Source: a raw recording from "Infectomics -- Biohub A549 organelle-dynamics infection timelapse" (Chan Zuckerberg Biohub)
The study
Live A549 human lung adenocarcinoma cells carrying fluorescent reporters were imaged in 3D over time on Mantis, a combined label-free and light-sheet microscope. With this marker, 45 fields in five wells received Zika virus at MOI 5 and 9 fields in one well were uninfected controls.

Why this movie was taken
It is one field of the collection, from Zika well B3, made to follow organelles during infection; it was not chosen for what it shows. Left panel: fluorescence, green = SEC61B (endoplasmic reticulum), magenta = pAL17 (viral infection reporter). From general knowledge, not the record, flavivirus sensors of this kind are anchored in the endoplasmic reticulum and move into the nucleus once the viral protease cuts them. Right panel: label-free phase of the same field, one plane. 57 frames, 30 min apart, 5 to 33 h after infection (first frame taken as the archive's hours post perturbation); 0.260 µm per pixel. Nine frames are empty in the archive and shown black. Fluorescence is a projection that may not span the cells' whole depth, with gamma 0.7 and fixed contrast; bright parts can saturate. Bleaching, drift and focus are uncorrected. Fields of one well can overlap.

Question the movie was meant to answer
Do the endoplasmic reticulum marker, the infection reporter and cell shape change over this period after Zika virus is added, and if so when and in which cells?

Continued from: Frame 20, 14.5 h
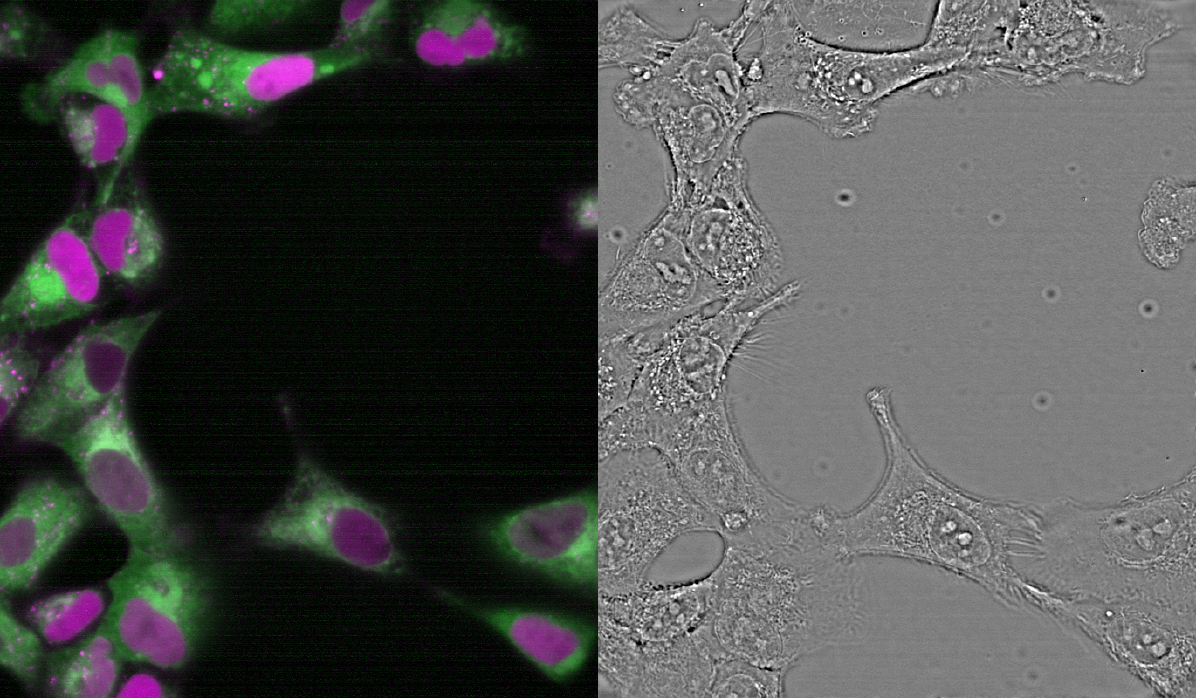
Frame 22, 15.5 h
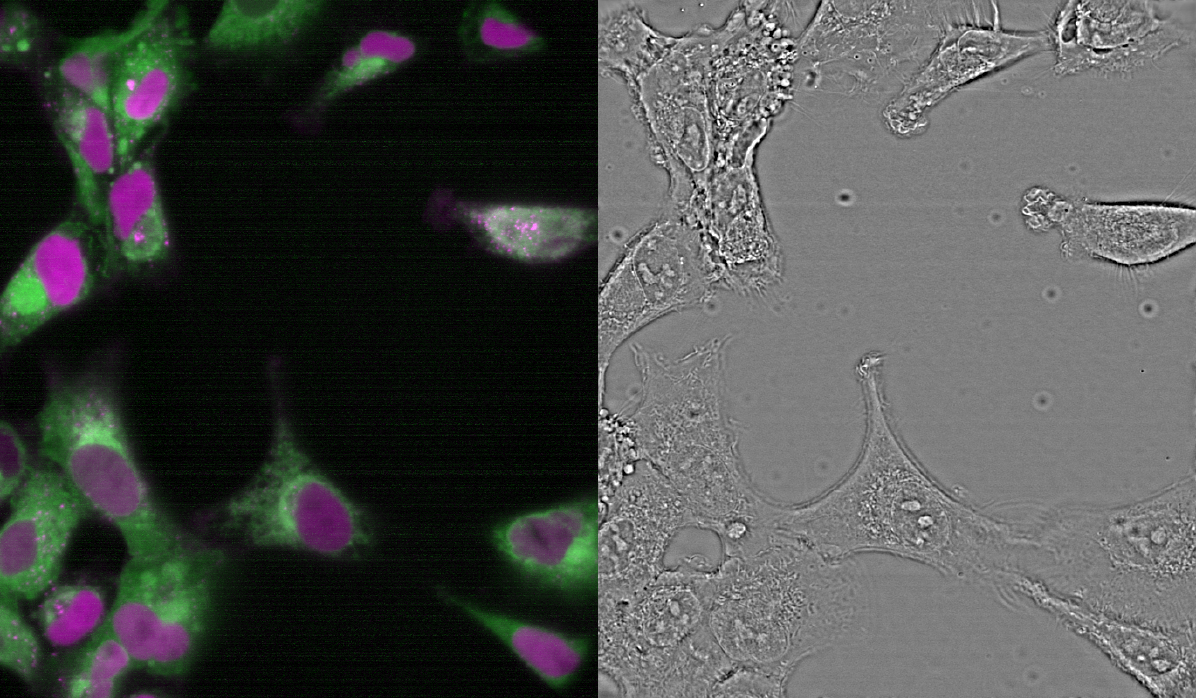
The strongly pAL17-positive upper cell loses its long attachment to its neighbour and recoils into the cluster. By 15.0 h it is a compact, blebbing body with SEC61B filling the blebs; by 15.5 h it is partly flattened again but still edged with blebs. Rounded SEC61B bodies remain beside its nucleus, so the earlier ones were probably not just an effect of spreading, though they may be dilated or condensed ER rather than viral structures. Its nucleus keeps its pAL17, arguing against mitosis or loss of the envelope.

The reporter-poor crawling cell reels in its pointed process and slides beyond the adjacent cell, which fans a broad lamella into the vacated space.

Beside the daughters, the middle cluster cell has gathered its former ER cap into a compact, dense SEC61B mass against its nucleus. The cell whose nuclear reporter rose earliest is thus among the first to condense its ER. In Zika-infected HeLa cells, ER clusters carrying viral proteins grow, merge and converge beside the nucleus (PMC10754076), which this resembles. The spindle cell's and one lower-cluster nucleus keep rising slowly in pAL17; the once kidney-shaped nucleus does not.

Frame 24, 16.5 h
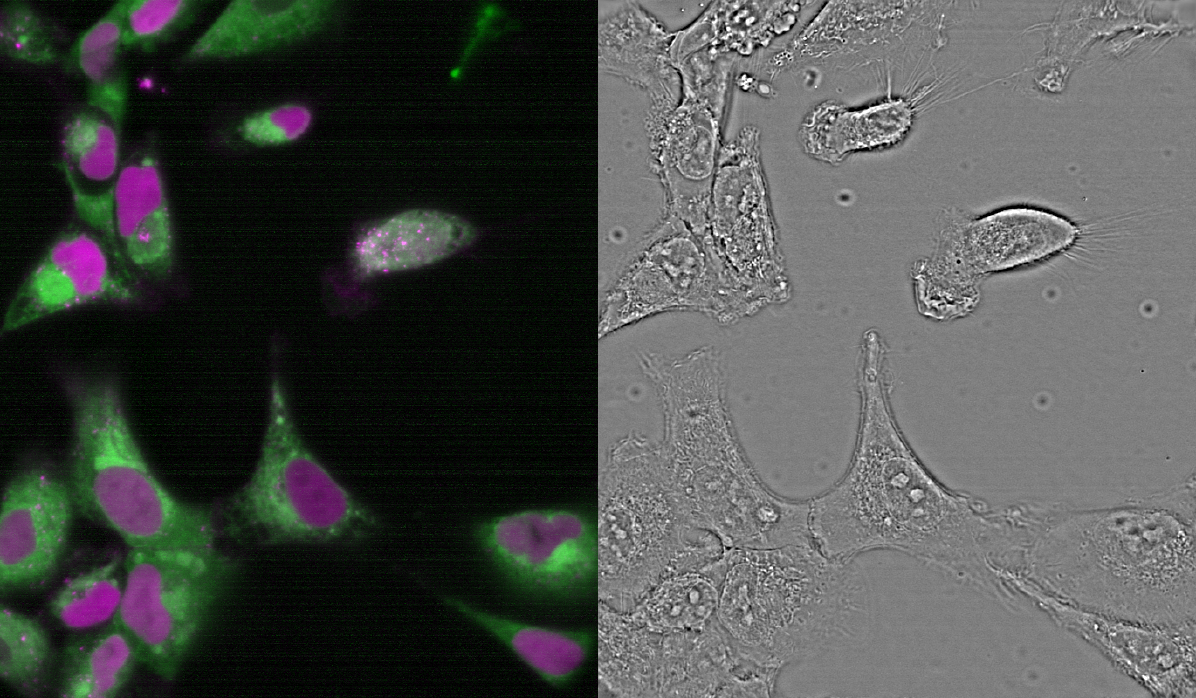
Two migrating cells release their rear adhesions and contract while still moving. The reporter-positive cell near the upper edge detaches from its neighbour and becomes a blebbing ball by 16.0 h. By 16.5 h it has a smoother body behind a ruffled front, with retraction fibres at its rear and SEC61B packed beside an intact, pAL17-positive nucleus. The incoming cell below follows, retracting its tail into a teardrop. Its lamellipodium holds faint pAL17 but little SEC61B, so the ER again lags behind the advancing edge. Its dim nucleus, clear at 16.0 h, is hard to distinguish by 16.5 h among diffuse and punctate reporter; overlap or compression is likelier than mitosis, but envelope loss is not excluded.

The strongly positive blebbing cell leaves the cluster upward. A neighbour blebs briefly, then smooths. The lower cells close the gap between them. The middle cluster cell keeps its compact SEC61B mass. The cell whose nucleus was once kidney-shaped now also gathers dense ER into an indentation of its nucleus, although its nuclear pAL17 has not risen. The lower-cluster nucleus beside the granular cell, by contrast, has nearly doubled in pAL17 since 12.5 h, as cleavage would predict.

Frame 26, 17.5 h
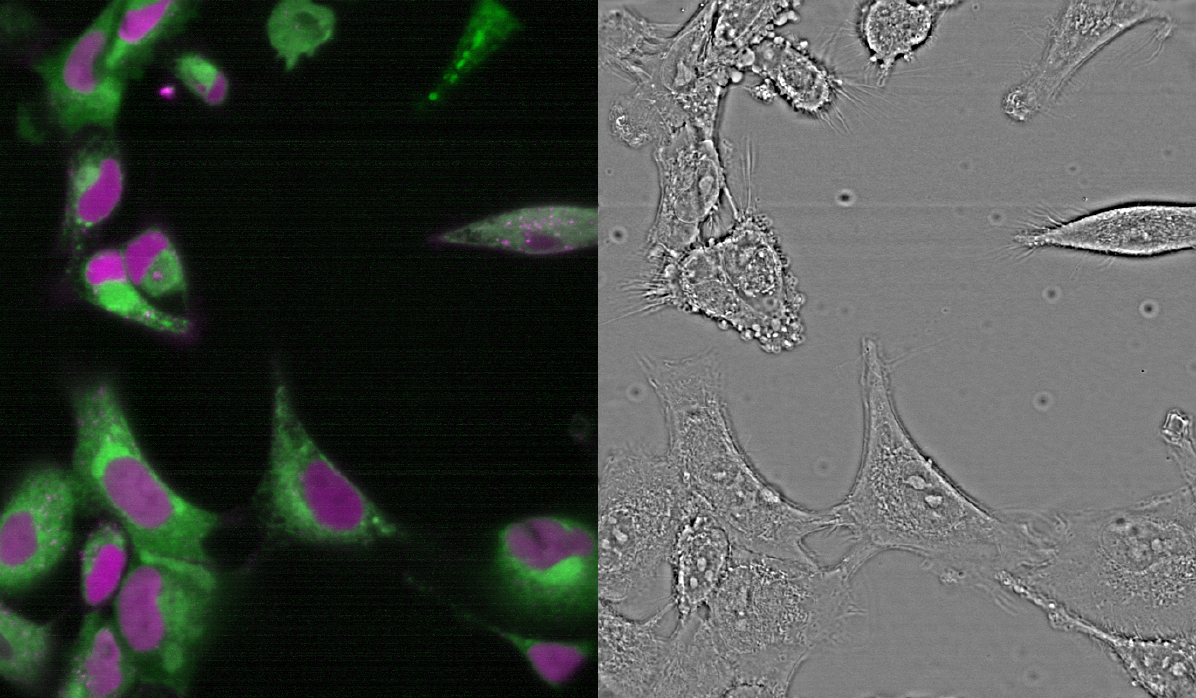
Two strongly reporter-positive cells of the cluster, the middle cluster cell and the long cell's lower daughter, now contract and detach from the upper daughter above. They stay joined to it through 17.0 h, but by 17.5 h they form a compact pair with a blebbing front and retraction fibres behind. Their nuclei keep pAL17, so the envelopes hold. The middle cluster cell's dense SEC61B mass stretches from a ball into a process along its partner's flank: this remodelled ER, whatever its cause, is still deformable and moves with the cytoplasm.

The teardrop cell reverses polarity by 17.0 h, its former front becoming a tail, then elongates away. Its dim nucleus is distinct again, so overlap or compression explains its earlier obscurity better than mitosis.

The small reporter-positive cell returns toward the upper cluster, blebbing. A reporter-poor cell above rounds up; contraction or mitosis cannot be separated. In the lower cluster, the lower-edge cell that switched earlier shrinks and its nucleus narrows, staying bright. Beside it, another nucleus has doubled in pAL17 since 12.5 h. The spindle cell's contacts thin to strands, and its nucleus, though still modest, has also about doubled since then. Nuclei in uninfected fields fade over the same hours, so a slow switch is likely in both.

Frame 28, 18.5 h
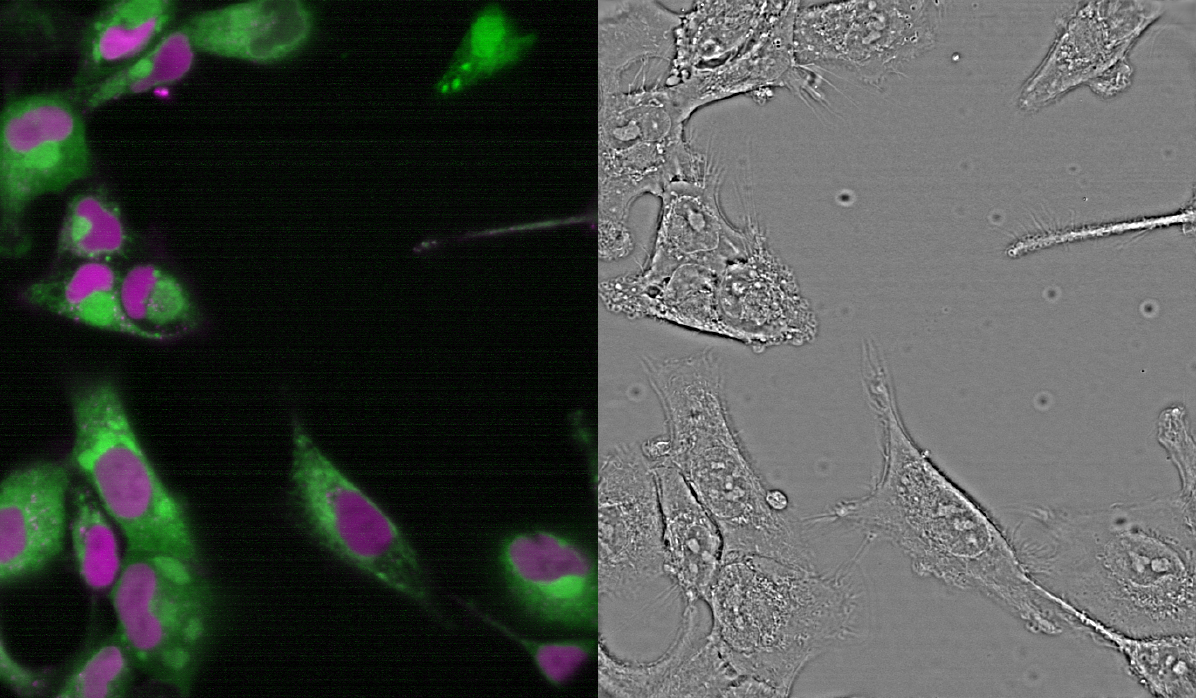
The strongly reporter-positive trio, the middle cluster cell and the long cell's two daughters, now shares one organisation: each cell gathers much of its SEC61B into a compact mass that indents its nucleus. The lower pair sheds most of its blebs, flattens and closes up to the upper daughter. As it does so, the middle cluster cell's stretched ER mass rounds up again and its partner's stays round, so these masses outlast contraction. The upper daughter's nucleus bends progressively around its own mass. In other work, Zika replication compartments beside the nucleus recruit ER and lie within a microtubule cage (PMC13517270). That is a plausible reading here, since uninfected fields show no such compact masses; bent nuclei alone are weaker evidence, because uninfected cells often have lobed ones. A neighbour above with a clearly pAL17-positive nucleus carries a similar mass.

The rounded reporter-poor cell respreads undivided with an intact dim nucleus, favouring contraction over mitosis. The shrunken lower cell also flattens, yet its nucleus stays bright, weakening compaction as the explanation. The granular cell shows more distinct rounded SEC61B patches, consistent with ER reorganisation after its reporter switch. The teardrop cell migrates out, trailing a thin tail, while the spindle cell releases the lower cluster, its nuclear pAL17 still at its raised level.

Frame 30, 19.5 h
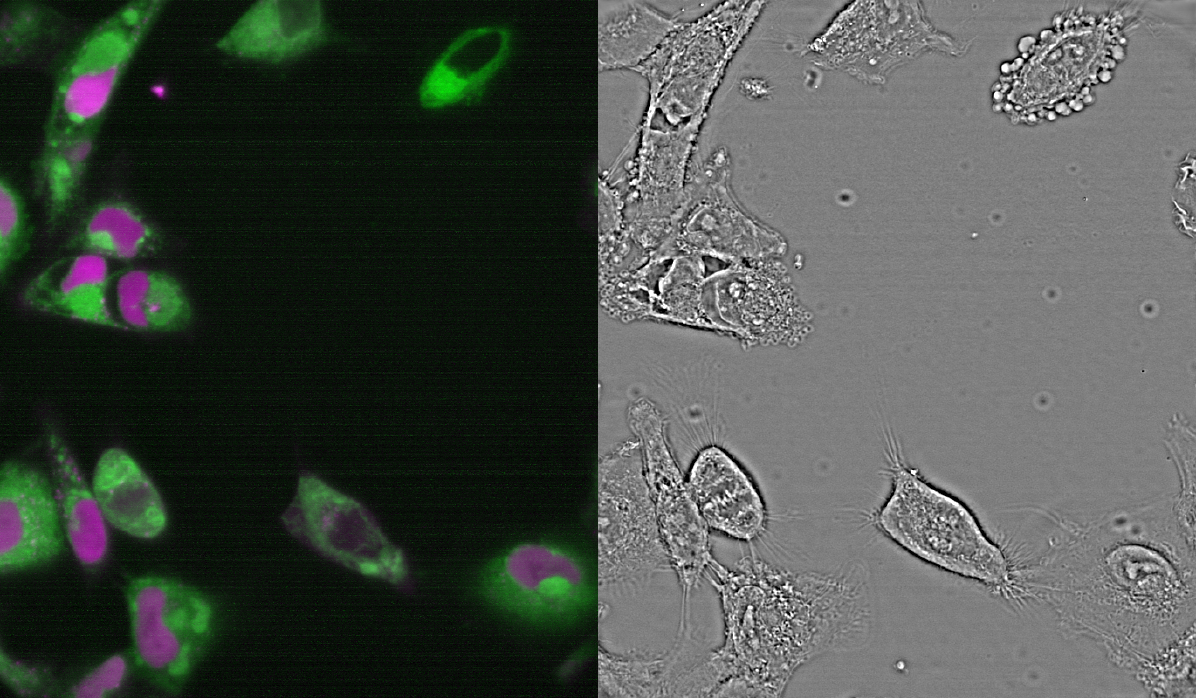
Two cells whose nuclear pAL17 had been rising appear to enter mitosis within half an hour of each other. In the lower-cluster cell, the nuclear pAL17 disperses by 19.0 h. By 19.5 h the cell has rounded up on retraction fibres, and phase shows band-like internal structure, probably condensed chromosomes, where SEC61B is excluded. The spindle cell keeps its nuclear reporter through 19.0 h, then loses it as it shortens and its ER clumps toward one end. Envelope breakdown is likely there too, pending division. Its phase image is less telling, so rupture remains possible. The nuclear loss therefore does not reverse the earlier sign of viral protease activity.

A cell near the upper edge, by contrast, blebs around its whole margin while SEC61B still closely rings its nucleus and thickens into a dense mass at one end. Its nucleus holds no detectable pAL17, so it probably does not express the reporter and its infection cannot be read. The blebs contain little ER, and this could be contraction or early death.

The positive trio keeps its juxtanuclear SEC61B masses and bent nuclei. In the lower daughter, a pAL17 spot becomes clearer where mass and nucleus meet. This persistence supports stable ER reorganisation.

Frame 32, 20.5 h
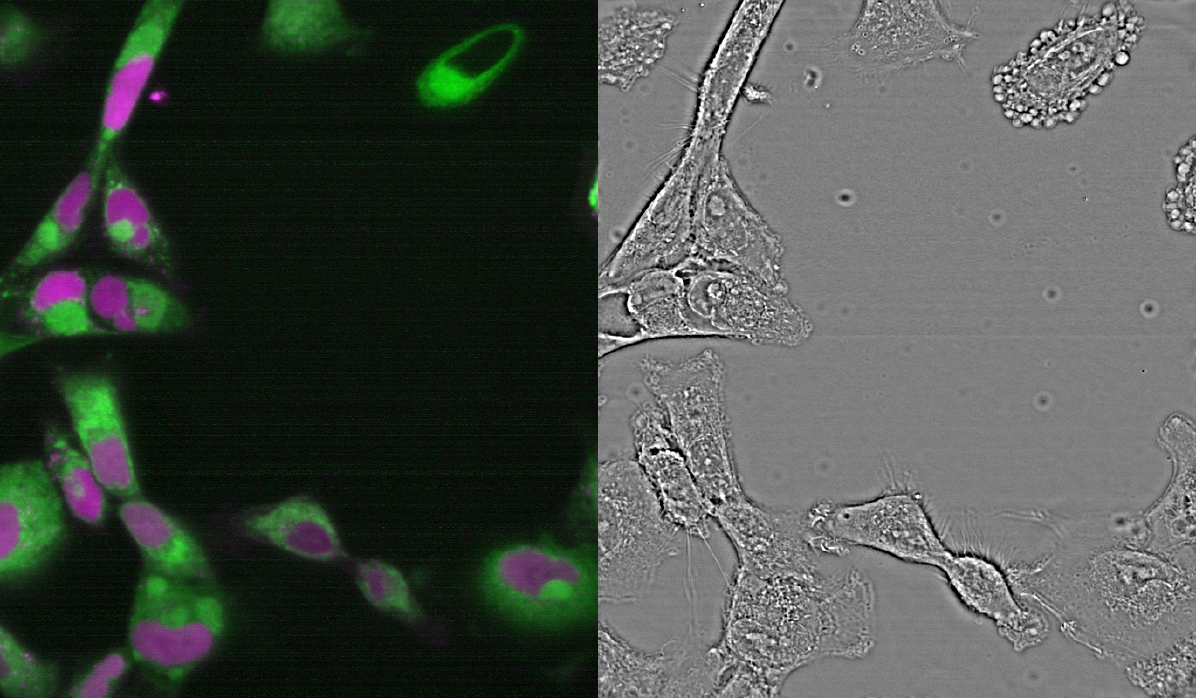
Both rounded cells complete mitosis, so envelope breakdown, not rupture, explains their nuclear pAL17 loss. The lower-cluster cell has two spreading daughters by 20.0 h, and their nuclear pAL17 strengthens by 20.5 h, fitting re-import of inherited reporter. The spindle cell is still round at 20.0 h; by 20.5 h its daughters share a narrow bridge, push out ruffled or blebbing ends and have faint reporter-positive nuclei. Division therefore continues in the Zika-exposed well, even in cells whose nuclear reporter had been rising.

The positive trio keeps its juxtanuclear SEC61B masses while two nuclei become more lobed, one almost wrapping its mass. The granular lower cell's nucleus also flattens into a crescent against rounded ER bodies. This supports mechanical coupling between reorganised ER and nucleus. The cell stretching above uncovers a neighbour whose nucleus looks brighter, so overlap or shape may mimic a switch.

The blebbing cell without pAL17 keeps blebbing, its ER still packed at one end around an intact nuclear rim; contraction and early injury cannot yet be separated.

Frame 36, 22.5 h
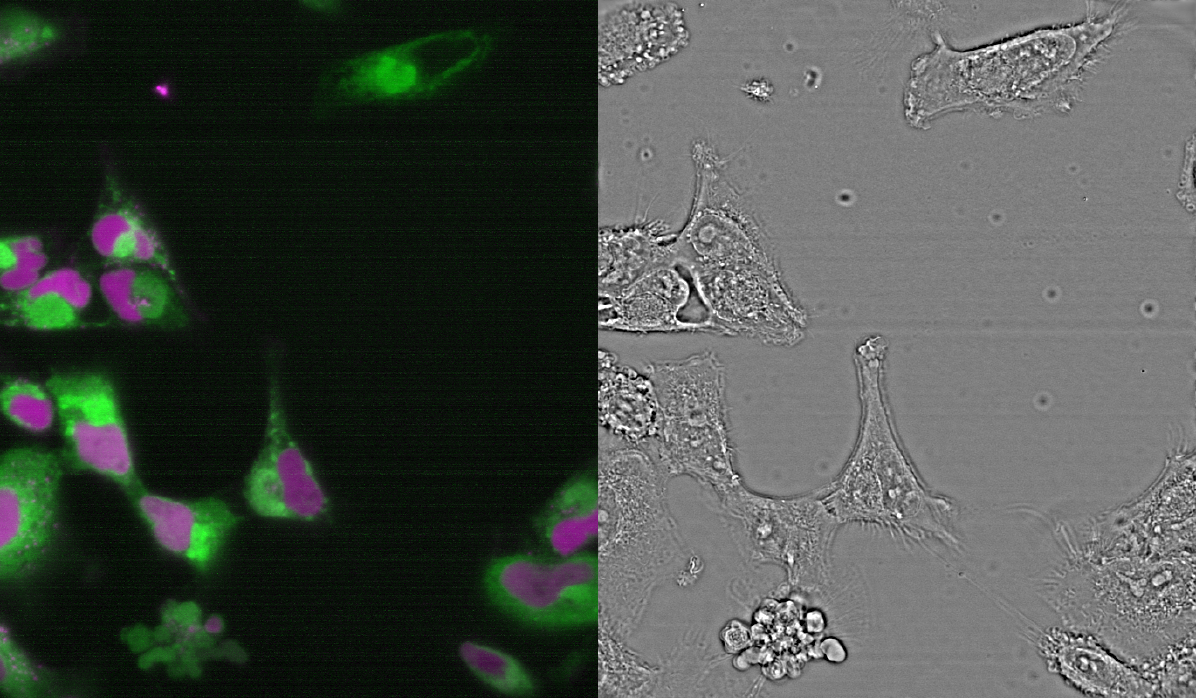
The granular lower cell dies abruptly, probably by apoptosis. It is still spread at 22.0 h, its crescent nucleus pressed against rounded ER bodies. By 22.5 h it has collapsed into large lobes filled with diffuse SEC61B, and its nuclear pAL17 pool is gone except for a small remnant. Caspase-driven contraction and nuclear breakdown would fit this speed, though lytic death is not excluded. This cell's nuclear reporter doubled by 12.5 h and its ER then reorganised, so virus-induced death is likely, but one cell cannot prove it.

The blebbing cell without pAL17 flattens by 22.0 h, so its contraction was reversible; its ER spreads, yet a compact round SEC61B mass stays beside the nucleus.

The spindle cell's daughters pull apart as their connection thins and retracts by 22.0 h. Both retain nuclear pAL17, consistent with continued re-import. In the positive cluster, a fourth nucleus, freed as the stretched cell above withdraws, bends around its own ER mass. The two daughters of the lower-cluster division, still joined by a thin strand, concentrate SEC61B into dense, irregular juxtanuclear patches within about 2 h of dividing, so ER condensation is spreading to more cells and does not wait for interphase to lengthen.

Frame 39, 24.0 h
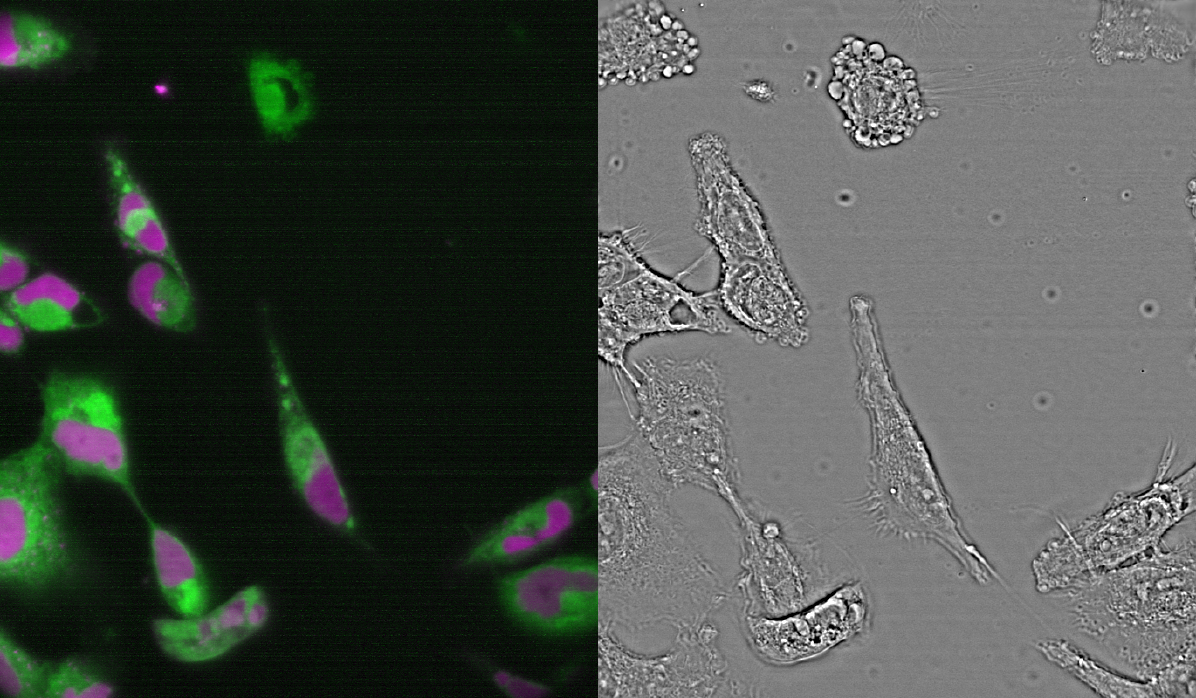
The collapsed lower cell does not reopen. It draws its lobes together by 23.0 h and by 23.5 h is a smooth, thick, curved body, refractile in phase. Several rounded pAL17-positive compartments appear inside it, clearest at 24.0 h. Nuclear fragmentation in a dying cell is the likelier explanation, because it shrank straight from a spread interphase cell; an abnormal mitosis rebuilding several small nuclei cannot be excluded without a chromosome label.

In the positive cluster, the upper daughter elongates and its nucleus shows two pAL17 lobes on either side of its SEC61B mass, while the lower daughter's stays crescent-shaped around a mass with a pAL17 spot at their border. The two sister cells below keep their dense ER patches as the connection left from their division narrows to a SEC61B-containing strand, so this condensation survives stretching. The upper cell without pAL17 abruptly rounds and blebs again by 24.0 h around a still-outlined nucleus, resembling its earlier reversible contraction. No dim nucleus clearly switches.

